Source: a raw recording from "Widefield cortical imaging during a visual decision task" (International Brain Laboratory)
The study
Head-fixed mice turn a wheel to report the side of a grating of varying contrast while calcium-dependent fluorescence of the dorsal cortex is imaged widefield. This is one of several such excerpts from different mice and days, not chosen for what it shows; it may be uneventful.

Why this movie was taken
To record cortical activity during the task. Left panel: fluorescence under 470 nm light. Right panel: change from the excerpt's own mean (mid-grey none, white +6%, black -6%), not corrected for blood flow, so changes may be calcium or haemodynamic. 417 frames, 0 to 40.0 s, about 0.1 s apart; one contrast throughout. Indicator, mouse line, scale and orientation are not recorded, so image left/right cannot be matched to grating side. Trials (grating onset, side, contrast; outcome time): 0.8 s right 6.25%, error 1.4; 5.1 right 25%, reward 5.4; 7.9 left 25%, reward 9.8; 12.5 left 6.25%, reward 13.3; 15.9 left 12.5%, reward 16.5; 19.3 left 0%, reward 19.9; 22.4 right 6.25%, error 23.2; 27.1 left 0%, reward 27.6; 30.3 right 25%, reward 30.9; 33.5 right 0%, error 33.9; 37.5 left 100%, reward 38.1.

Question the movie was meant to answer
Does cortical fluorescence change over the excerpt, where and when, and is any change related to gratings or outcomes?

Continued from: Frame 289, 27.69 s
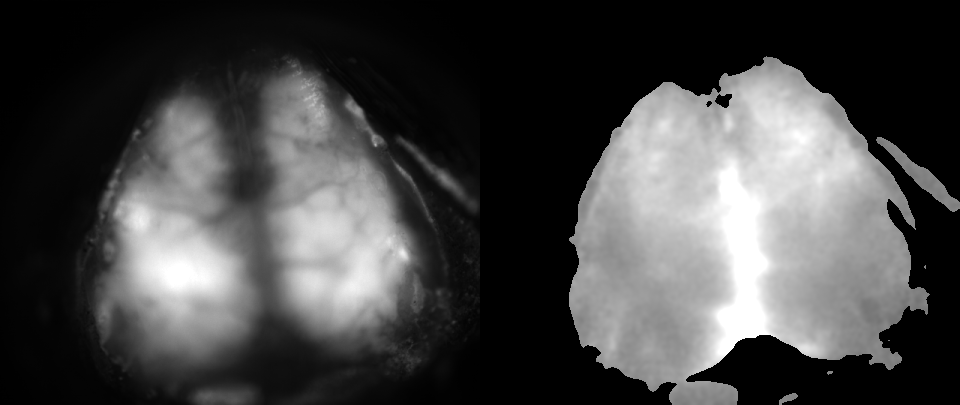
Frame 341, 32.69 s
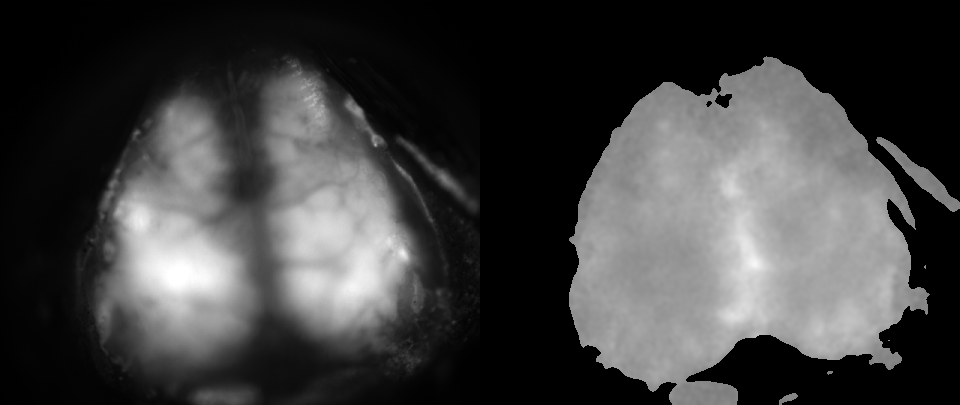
Somatomotor cortex repeats its clearest cycle: quiet before the grating, then strongly active on both sides around the reward. After the 27.6 s reward a bilateral band joins anterolateral and medial central cortex, vivid at 27.98–28.08 s when the sinus has briefly subsided, so calcium explains it; it is gone by 28.56 s. Paired dips stand out at 30.19 s, just before the 30.3 s grating, as would fit limbs held still, unlike the previous trial. They lift from about 30.58 s and are bright bands by 30.87 s, so the turn rather than the 30.9 s reward probably starts the activity. By 31.06 s overlapping territories, slightly more anterolateral, are intensely bright with the sinus only mildly so. By 31.83 s only a weak focus remains in one hemisphere, and by 32.69 s cortex is close to its mean.

Posterior, probably visual, cortex is low on both sides at 31.06 s, with no one-sided response to the 25% grating, though a brief earlier one could be missed. Beside the posterior midline, a soft brightening at 30.19 s spreads wider than the sinus, so retrosplenial activity may contribute. The sharp flare at 29.33 s follows the vessel and is probably displaced blood or brain movement.

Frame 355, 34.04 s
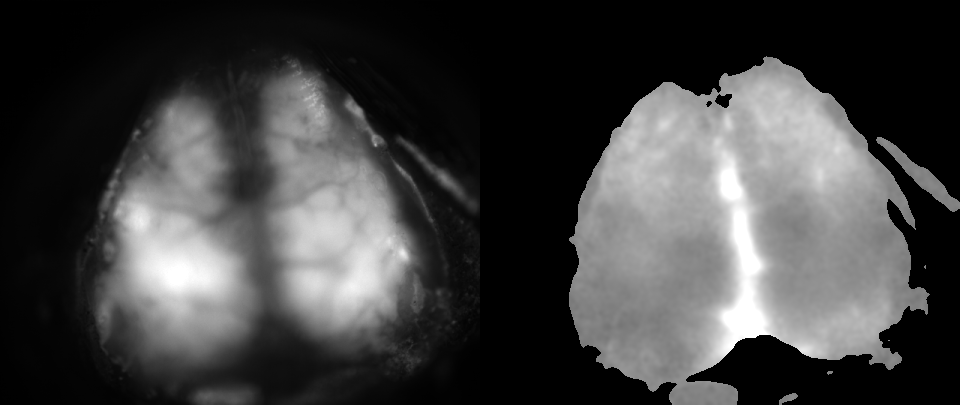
Somatomotor cortex falls quiet on both sides just before a trial with no visible grating, then begins to recover before the error. Its paired dips emerge by 33.17 s and are deepest at 33.56 s, extending medially while the sinus stays near its mean, so lost light cannot account for them. Their build-up over about 0.4 s ahead of the 33.5 s onset again suits lower firing while the limbs are held still, though blood may contribute.

Posterolateral, probably visual, cortex brightens on both sides as the dips deepen. It is already rising at 33.37 s and no grating appears, which supports a waiting or alert state over a sensory response.

By 33.85 s, just before the outcome, only a shallow dip remains in one hemisphere and anterior cortex is brighter; neurons driving the wheel turn are probably becoming active. At 34.04 s anterolateral cortex is mildly bright on both sides, with a tiny focus in one, but the intense sinus flare inflates this gain, and no strong error response is evident yet.

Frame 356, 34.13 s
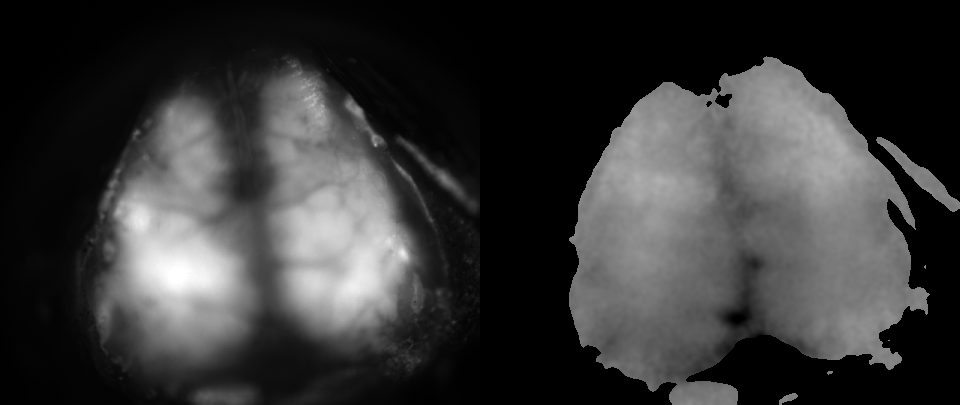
Somatomotor cortex is weakly active on both sides about 0.2 s after the error. Its anterolateral territories remain above their mean as most of the cortex dims, so the gain at 34.04 s was partly real. In one hemisphere the tiny focus has given way to a broader soft patch; in the other, a modest band now stands out from darker surroundings. Calcium entering neurons that drive or sense the end of the wheel turn is the likely source, although a reaction to the error could add to it. Both this error and the one at 23.2 s are so far followed by weaker activation than the first.

The sagittal sinus drops from an intense flare to below its mean within 0.1 s, deepest in the same posterior spots, as if blood refills it when the turn ends or the brain shifts back. No grating was shown in this trial, so grating light cannot account for the flare that preceded it. Medial central and posteromedial cortex also fall slightly low, but the vessel change spreads into them and prevents reading this as reduced firing. Posterior, probably visual, cortex shows no distinct error response.

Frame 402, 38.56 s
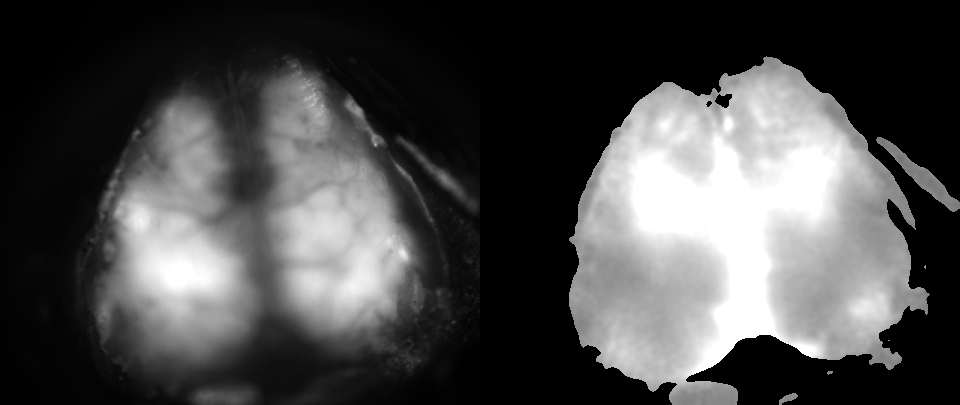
Visual cortex responds to the only full-contrast grating, and somatomotor cortex then activates strongly on both sides. Posterolateral, probably visual, cortex is mildly bright bilaterally at 34.90 s and well below its mean by 36.35 s, while anterolateral cortex is bright, so a field-wide dimming cannot explain it. Blood following the earlier activity or reduced firing could. The dip is mostly gone by 37.12 s, and both sides brighten by 37.31 s, before the grating; this first brightening is an alert state or spontaneous.

After the left grating at 37.5 s, a compact posterolateral patch in one hemisphere rises from just below its surroundings at 37.60 s to nearly 2% above them at 37.79 s, peaking about 2.5% above at 38.08 s. It starts within 0.2 s, as visual cortex should, and ahead of reward; the opposite side lacks it. The same spot brightened after each of three other full-contrast left gratings recorded from this mouse on neighbouring days, but not consistently after four right ones. One-sided visual input is therefore the best explanation. A neighbouring, more medial spot was already bright before onset and is not a grating response.

Medial central cortex is still relatively low at 37.79 s. Anterolateral cortex starts rising then, before the 38.1 s reward, probably with the turn. By 38.56 s broad somatomotor territories exceed +6% and merge with the midline, where the sinus flare inflates the gain and hides any retrosplenial share.

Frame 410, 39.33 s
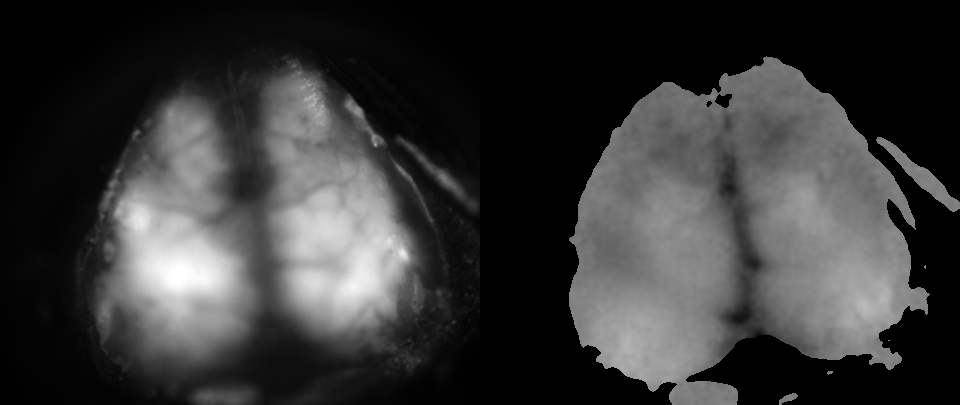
Somatomotor cortex winds down within about 1.2 s of the reward, and its two sides fade at different rates. At 38.65 s a compact focus dominates one hemisphere; from 38.85 to 39.04 s its more anterolateral partner is the brighter. This reversal holds while the sinus and the cortex around it flicker up and down, so neurons on the second side probably stay active longer, perhaps with licking or the end of the turn. By 39.33 s only faint medial central brightness remains, as firing eases and calcium is cleared, and anterior cortex is low on both sides, from reduced firing or arriving blood.

The one-sided posterolateral, probably visual, patch weakens by 38.85 s. A small remnant persists at 39.33 s, but the opposite posterior cortex is then mildly bright too, so the grating response itself has probably ended with the trial.

The wide midline band shrinks to the sinus within 0.1 s of 38.56 s, which points to the vessel, or brain movement, rather than sustained retrosplenial firing.

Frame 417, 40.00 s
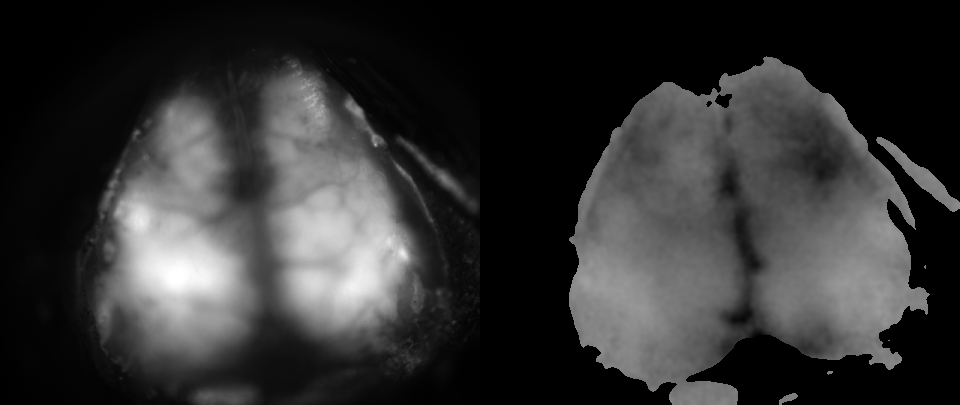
Somatomotor cortex enters its below-mean phase again, about 1.4–1.9 s after the reward, and more deeply in one hemisphere. The medial central brightness fades while an anterolateral dip builds from about 39.5 s into a compact, patchy minimum by 39.90–40.00 s; its partner stays shallow. The sagittal sinus only flickers below its mean, so a field-wide dimming cannot explain this local, uneven deepening. The timing suits blood arriving after the strong activation, while firing may also fall as the limbs quieten; without blood-flow correction the two remain mixed.

Posterior, probably visual, cortex loses its small remnant of brightness. A dip appears at the posterior edge of the hemisphere with the deeper anterior dip by 39.62 s, and eases slightly by 40.00 s; no new grating drives it.

Across the excerpt, somatomotor cortex repeatedly activates around choices, usually starting before the outcome, then usually falls below its mean. Movement probably links these cycles better than reward or contrast. Visual cortex gave one convincing grating response, to the full-contrast grating; responses to weaker gratings remain unproven.

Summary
The dorsal cortex works as paired, coupled areas: visual cortex receives the grating, while somatomotor cortex drives and senses turning, licking and posture. Here somatomotor cortex cycled repeatedly. It lay below the rest of the cortex at ten of eleven trial onsets, rose on both sides as the mouse answered, and peaked 0.1–0.6 s after the outcome (1.54, 5.87, 10.10, 13.46, 17.12, 20.29, 27.98, 31.06 and 38.65 s), more weakly after the later errors (23.56 and 34.13 s). A second, medial central wave followed some rewards by 1.3–1.8 s (14.62, 18.27, 21.54 s). Calcium entry best explains these rises, which stood out even when the sagittal sinus was at or below its mean.

Below-mean phases usually followed, deepest at 26.15 s and present again at 40.00 s, as firing fell, blood arrived, or both. Posterior, probably visual, cortex often brightened before gratings, and gave a one-sided response to the full-contrast grating from 37.69 s. Retrosplenial cortex flashed on both sides at 26.35 s. Sharp sinus flares accompanied most choices. They followed the vessels, with almost no brightening outside the brain, so displaced blood or slight brain movement is likelier than stray light; veins draining to this sinus lose blood when mice start running (PMC11931294).

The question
Largely answered. Cortical fluorescence clearly changes, mainly in paired, probably somatomotor, territories around choices. In ten of eleven trials their rise began before the outcome, and at 5.4 s the two were too close to separate; so reward or error cannot usually start it. A visible grating is not required (19.7, 33.8 s). Movement is the likeliest link, as in other mice doing such a task, where widespread bilateral activity precedes the turn (PMC8324299), but wheel and lick traces are absent.

One grating response is convincing: at 37.69–38.08 s a compact patch brightened in one hemisphere within 0.2 s of the full-contrast left grating. The same spot brightened after three other such gratings in this mouse on neighbouring days, but not consistently after four right ones. Weaker gratings gave no distinct response; the patch at 8.65–9.13 s came late. Slow decreases cannot be assigned to calcium or blood.

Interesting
1. The two hemispheres activate and fade unequally: one focus led at 9.42 s, and dominance reversed at 38.65–38.85 s. This could reflect different limbs, or choice signals passing across the callosum. I am fairly sure of the asymmetry, unsure of its cause. Paw tracking over many trials, then silencing one side, would test it.

2. Somatomotor cortex dips before most trials (15.38, 22.31, 33.17 s), and posterior cortex sometimes brightens with or near these dips (33.37 and 37.31 s). This might be a waiting state with limbs still and vision alert; in another task, activity in orofacial sensorimotor cortex falls while mice must withhold licking (PMC8285666). Confidence is high for the dips and low for the pairing, since 26.63 s broke it. Aligning blood-corrected signals to wheel stillness and pupil size would test it.

3. The deepest suppression (26.15 s) followed only weak activation after an error and recovered by 26.92 s, just after the retrosplenial flash. It could mean active suppression or a change in arousal, rather than blood drawn by earlier firing. Confidence is low from one event. Blood-corrected imaging across many errors, with electrode recordings of firing, would test it.

